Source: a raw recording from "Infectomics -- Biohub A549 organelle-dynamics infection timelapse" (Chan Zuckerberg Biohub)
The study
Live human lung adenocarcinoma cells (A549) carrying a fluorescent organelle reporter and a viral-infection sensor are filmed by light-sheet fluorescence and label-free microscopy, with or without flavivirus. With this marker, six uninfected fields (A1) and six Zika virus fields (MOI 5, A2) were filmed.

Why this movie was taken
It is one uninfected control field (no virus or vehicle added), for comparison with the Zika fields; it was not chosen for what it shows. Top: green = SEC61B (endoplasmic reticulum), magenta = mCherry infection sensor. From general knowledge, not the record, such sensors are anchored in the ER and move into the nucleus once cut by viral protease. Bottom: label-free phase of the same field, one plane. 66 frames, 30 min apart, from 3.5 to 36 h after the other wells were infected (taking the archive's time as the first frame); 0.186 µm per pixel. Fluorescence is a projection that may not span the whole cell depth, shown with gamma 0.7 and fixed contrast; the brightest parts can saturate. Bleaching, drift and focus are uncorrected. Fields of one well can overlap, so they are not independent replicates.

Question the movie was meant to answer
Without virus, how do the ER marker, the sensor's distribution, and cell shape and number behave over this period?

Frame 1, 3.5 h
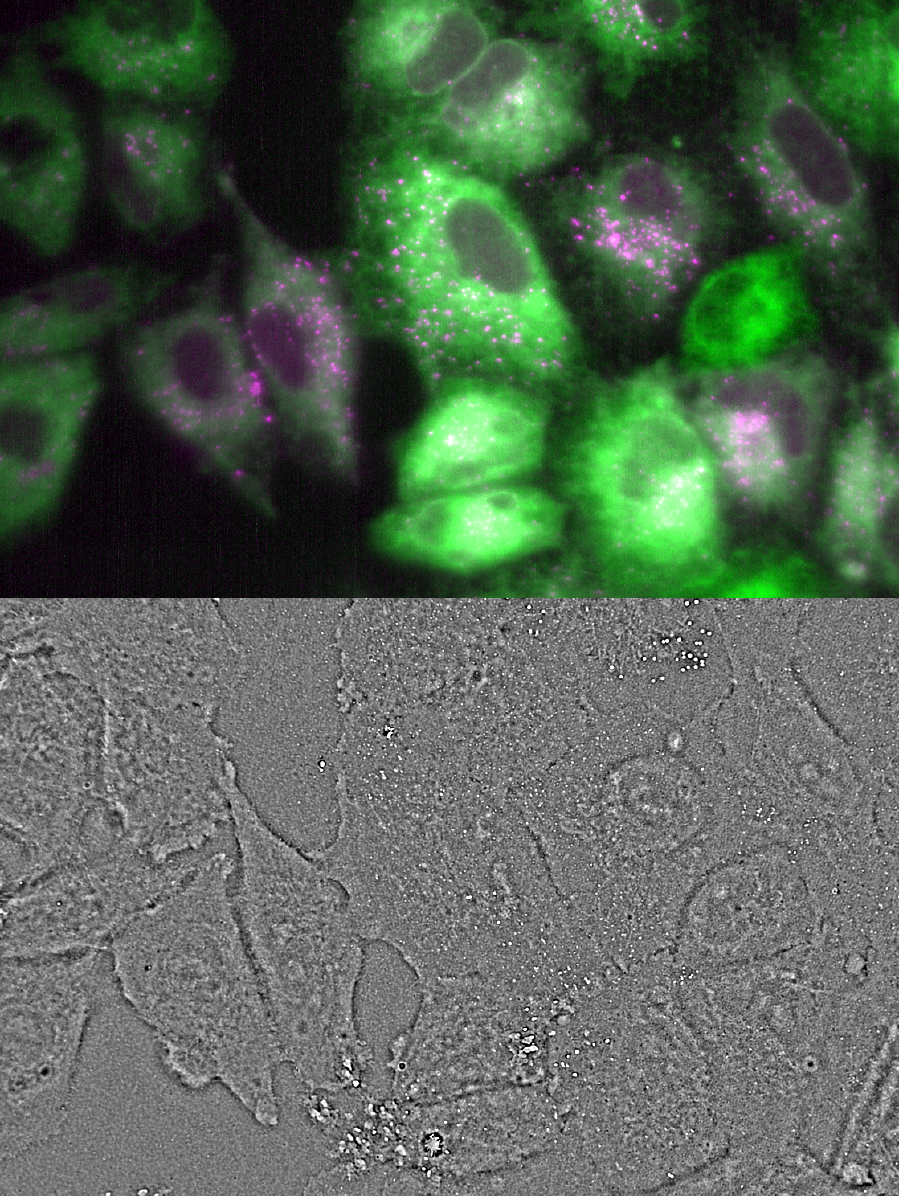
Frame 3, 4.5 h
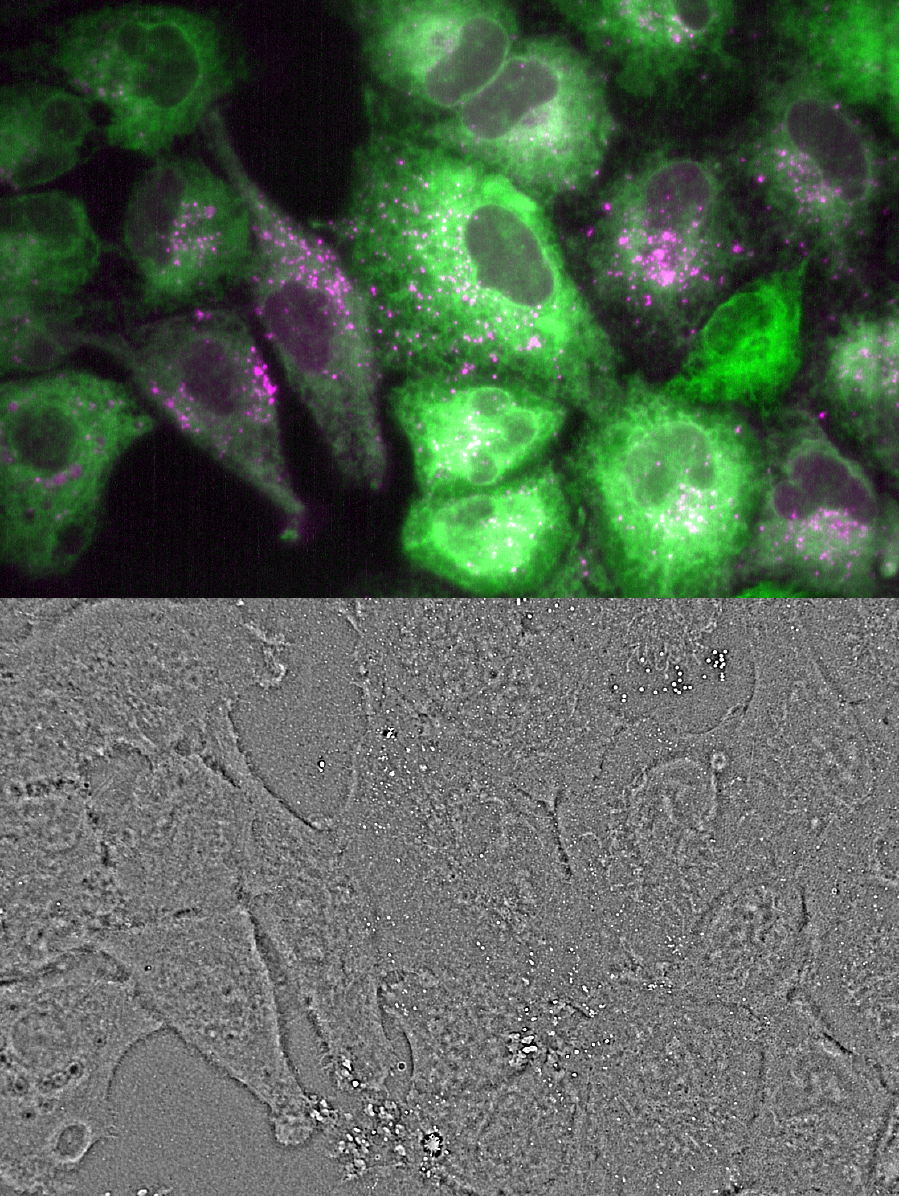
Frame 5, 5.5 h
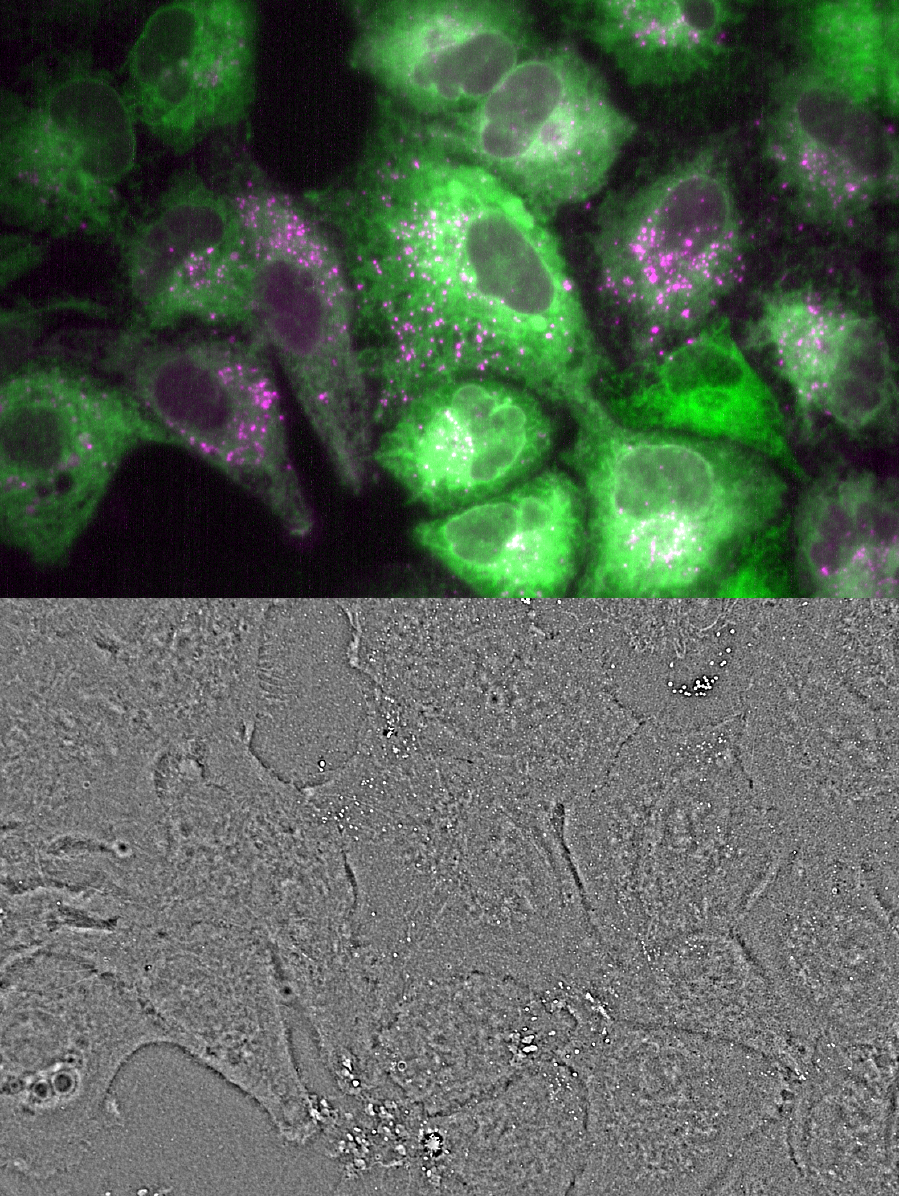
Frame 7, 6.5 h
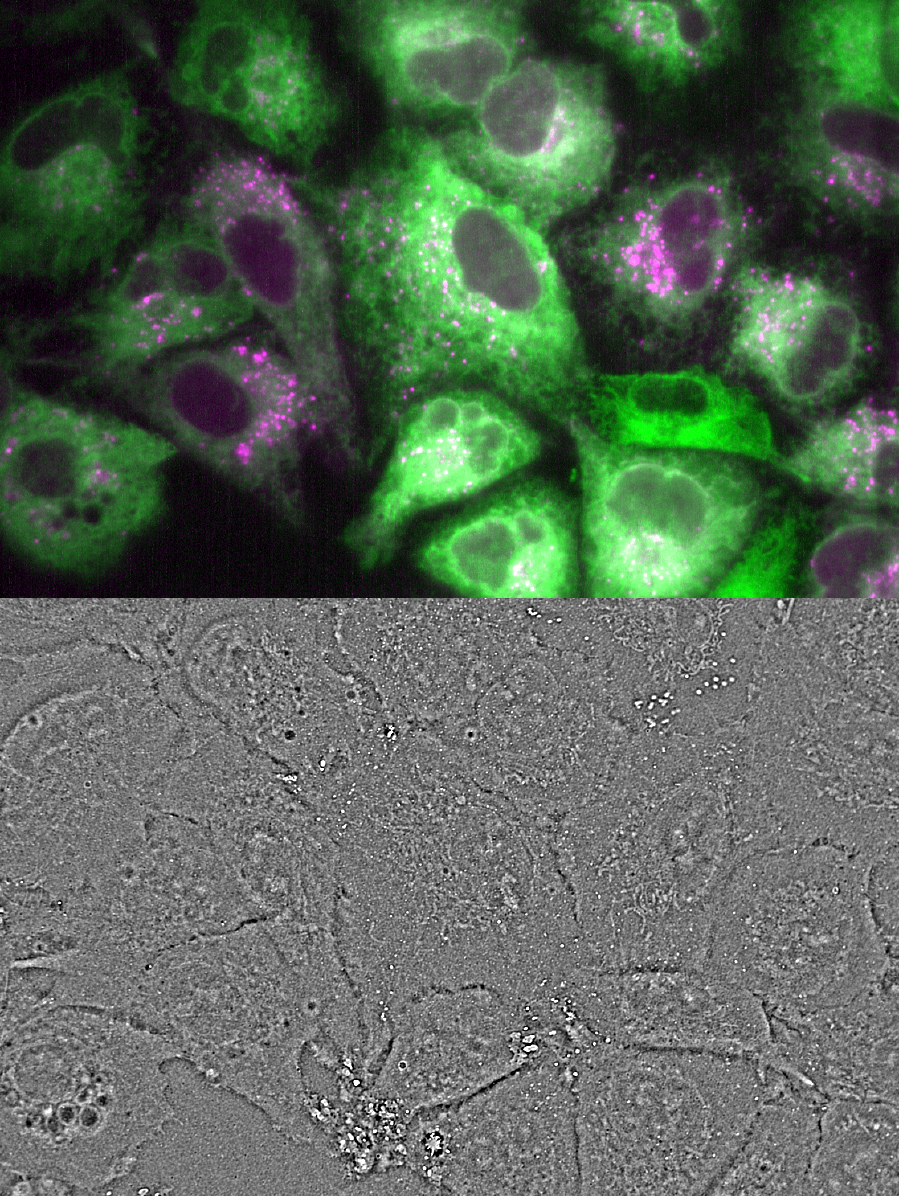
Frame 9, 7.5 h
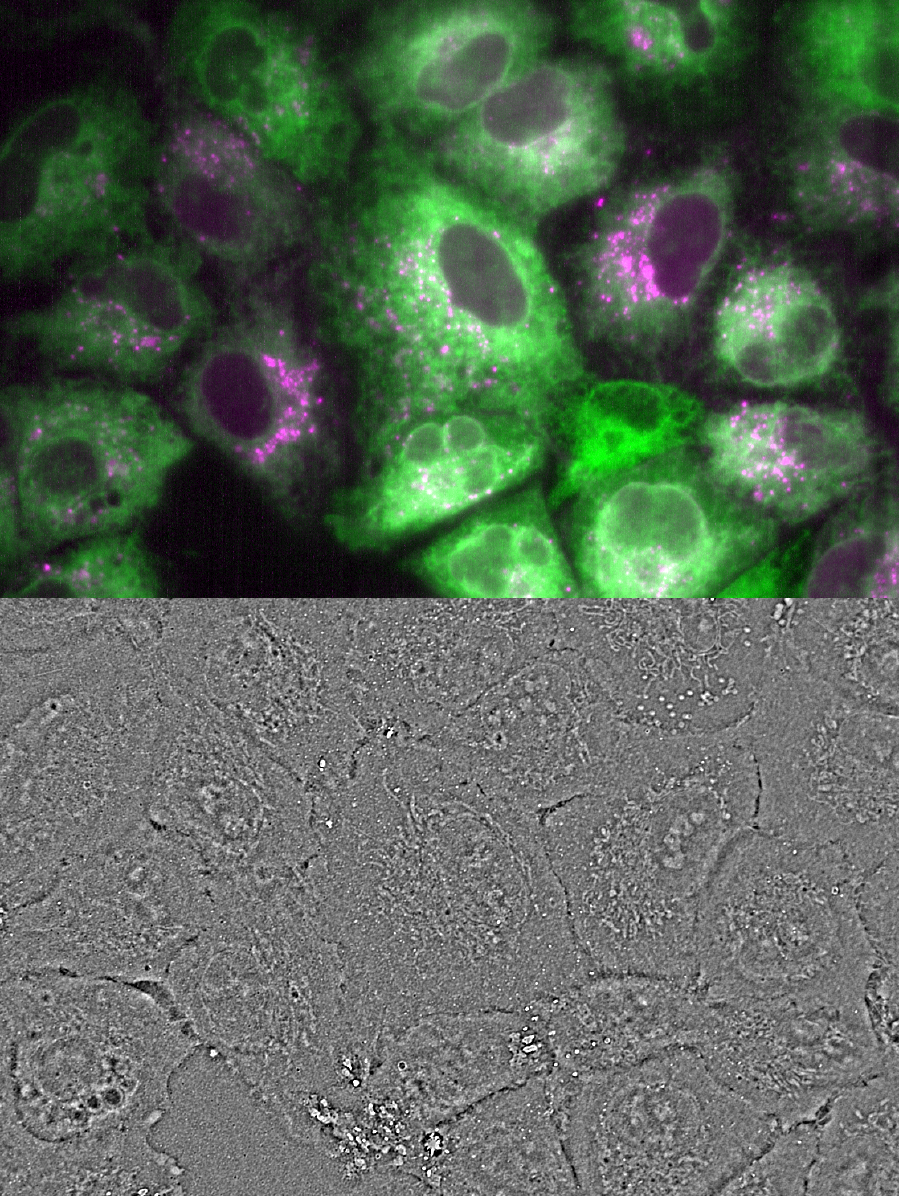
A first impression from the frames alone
Sensor puncta without matching ER marker could be a reading of basal ER turnover. The sensor is expected to sit in the ER, yet from the first frames much of it is in discrete puncta. In low-SEC61B cells these puncta have no visible SEC61B counterpart. mCherry resists lysosomal acid and proteases, while many green tags are quenched, so red-only puncta are what ER fragments delivered to lysosomes by ER-phagy would look like. If so, puncta load per cell reports basal ER turnover or degradation of misfolded sensor, and its large cell-to-cell spread without virus is itself a result. It also matters for the Zika comparison, because flavivirus protease is known to act on an ER-phagy receptor. The movie does not show what the puncta are.

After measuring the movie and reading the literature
Red sensor dots lack matching ER marker
In lung cells the red infection sensor forms small dots that carry almost none of the green ER marker expected there, as would happen if the red tag were stored in lysosomes or in clumps, but no test in this dataset can say which.

The tests that would name these dots (a lysosome marker, bafilomycin, loss of ATG7 or FAM134B) cannot be run on these movies. What follows establishes what the dots look like, not what they are.

The sensor should outline the ER. It does so faintly, but much of its signal sits in discrete, mostly perinuclear dots. In 50 of 50 sampled frames from five movies, red at the dots stands 1.4-2.2 times above its surroundings while green rises at most 5%; spots picked in green rise 17-39%, so the measurement could have found them. In 12 of 12 ROI-frames the dots carry 0.3-5.7% of the green expected of local ER, including in the bright-SEC61B cell. A small green excess remains in 48 of 50 frames, so "strongly depleted" is accurate and "none" is not. Channel shift and saturation do not explain this. Sensor-poor cells argue against autofluorescence in 3 of 5 boxes; two boxes held 13 and 30 strong spots, perhaps from neighbours. The five movies come from two wells and the fields may overlap.

Projection cannot create the dots. It could hide a green hole or weak green beneath ER at another depth, so the lack of a hole does not separate lysosome from aggregate.

In 2 of 2 infected cells followed, dots remain after the nucleus fills with sensor. In one, diffuse sensor falls from 0.290 to 0.079, but dot amplitude also halves, as does much of that field; in the other, diffuse sensor falls by only a third and dot amplitude does not fall. These cells were picked for bright dots. They suggest a pool poorly released by the protease, which fits a lysosome interior but fits a compact aggregate too.

Red-only puncta are an established sign of lysosomal delivery, so I favour a lysosomal store at about 65%. SEC61B and the sensor are different proteins, so this is not a true tandem reporter: a marker that never entered the dots looks like one quenched there.

That dot load measures basal ER turnover is weaker still. Across 47 hand-drawn measurements load followed diffuse sensor (rho 0.64), significantly in only 2 of 4 frames; it followed SEC61B in one frame. Disposal of excess sensor, or general autophagy of mCherry, would do the same. Yeast dispose of excess ER membrane proteins constitutively. Flavivirus cleavage of FAM134B is reported (review; primary paper unavailable) but not tested here.

The record reports none of this and has no paper. The nearest opened paper, PMC11864615, already has the principle with LAMP1. What is left is a practical caution for scoring this sensor: some cytoplasmic red may never translocate.

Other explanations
(a) Route rival within lysosomal storage: disposal of excess or misfolded sensor, or general autophagy, without whole-ER turnover, about 35%. For: pooled load-sensor correlation, significant in 2 of 4 frames; mCherry without an ER anchor forms LC3-positive puncta. Against: nothing separates it from ER-phagy.
(b) Sensor aggregates or condensates on or in the ER that exclude SEC61B, about 25%. For: no green dip, slight green excess, partial persistence after protease activity. Against: only the perinuclear, lysosome-like clustering, which is suggestive.
(c) Golgi or endosomal mis-sorting of the anchor, about 5%.
(d) Autofluorescence, bleed-through, misregistration or display, about 5%, mainly for dim spots. For: 2 of 5 sensor-poor boxes contain 13 and 30 strong spots. Against: the other 3 have 2-4; shift scan and green-spot positive control.
(e) Dense ER with the same composition: excluded in the 12 ROI-frames measured.

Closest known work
Nearest: PMC11864615 (opened). Red-only or Halo-only puncta after ER delivery to LAMP1-positive lysosomes, where GFP is quenched. Same colour logic; here the colours are on two different proteins and there is no lysosome marker. Left as new: only that this flavivirus sensor shows such puncta in A549 cells, and that some remain after translocation in 2 of 2 cells followed.
PMC3931630 (opened): mCherry persists in lysosomes and is released from lysosomal fusions; different cargo.
PMC10085801 (opened): same in C. elegans.
PMC13399571 (opened): mCherry without ER anchor in LC3-positive puncta, and nuclear mCherry without virus.
PMC7744050 (opened): yeast constitutive ER-phagy of excess membrane proteins, Sec61 a basal cargo.
PMC13485560 (opened): free mCherry from mCherry-Sec61B by blot, reduced by PRRSV.
PMC9640912, PMC12336820 (passages opened): FlavER reporter, mCherry luminal; no puncta in the passages returned.
PMC13392929 (opened): review of NS2B3 cleavage of FAM134B; primary paper not available.

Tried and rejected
Misregistration (about 1 px; shift scan negative). Saturation (excluded). Green holes as proof of a separate organelle: not found. Phase counterpart: inconsistent between cells. Autofluorescence: argued against in 3 of 5 boxes, unresolved in 2. Rising counts as accumulation: not claimed, since amplitude falls. Zika effect on puncta load: not tested with matched cells.
Projection and processing: projection cannot make red puncta, but it overlays ER from other depths, so it can hide green holes and, if it is a maximum projection, weak green at a punctum. It should not hide a green spot as strong relative to its surroundings as the red one. Red and blue channels are identical in the decoded frames checked, giving no sign of colour compression error. Per-spot distributions as well as medians were examined.

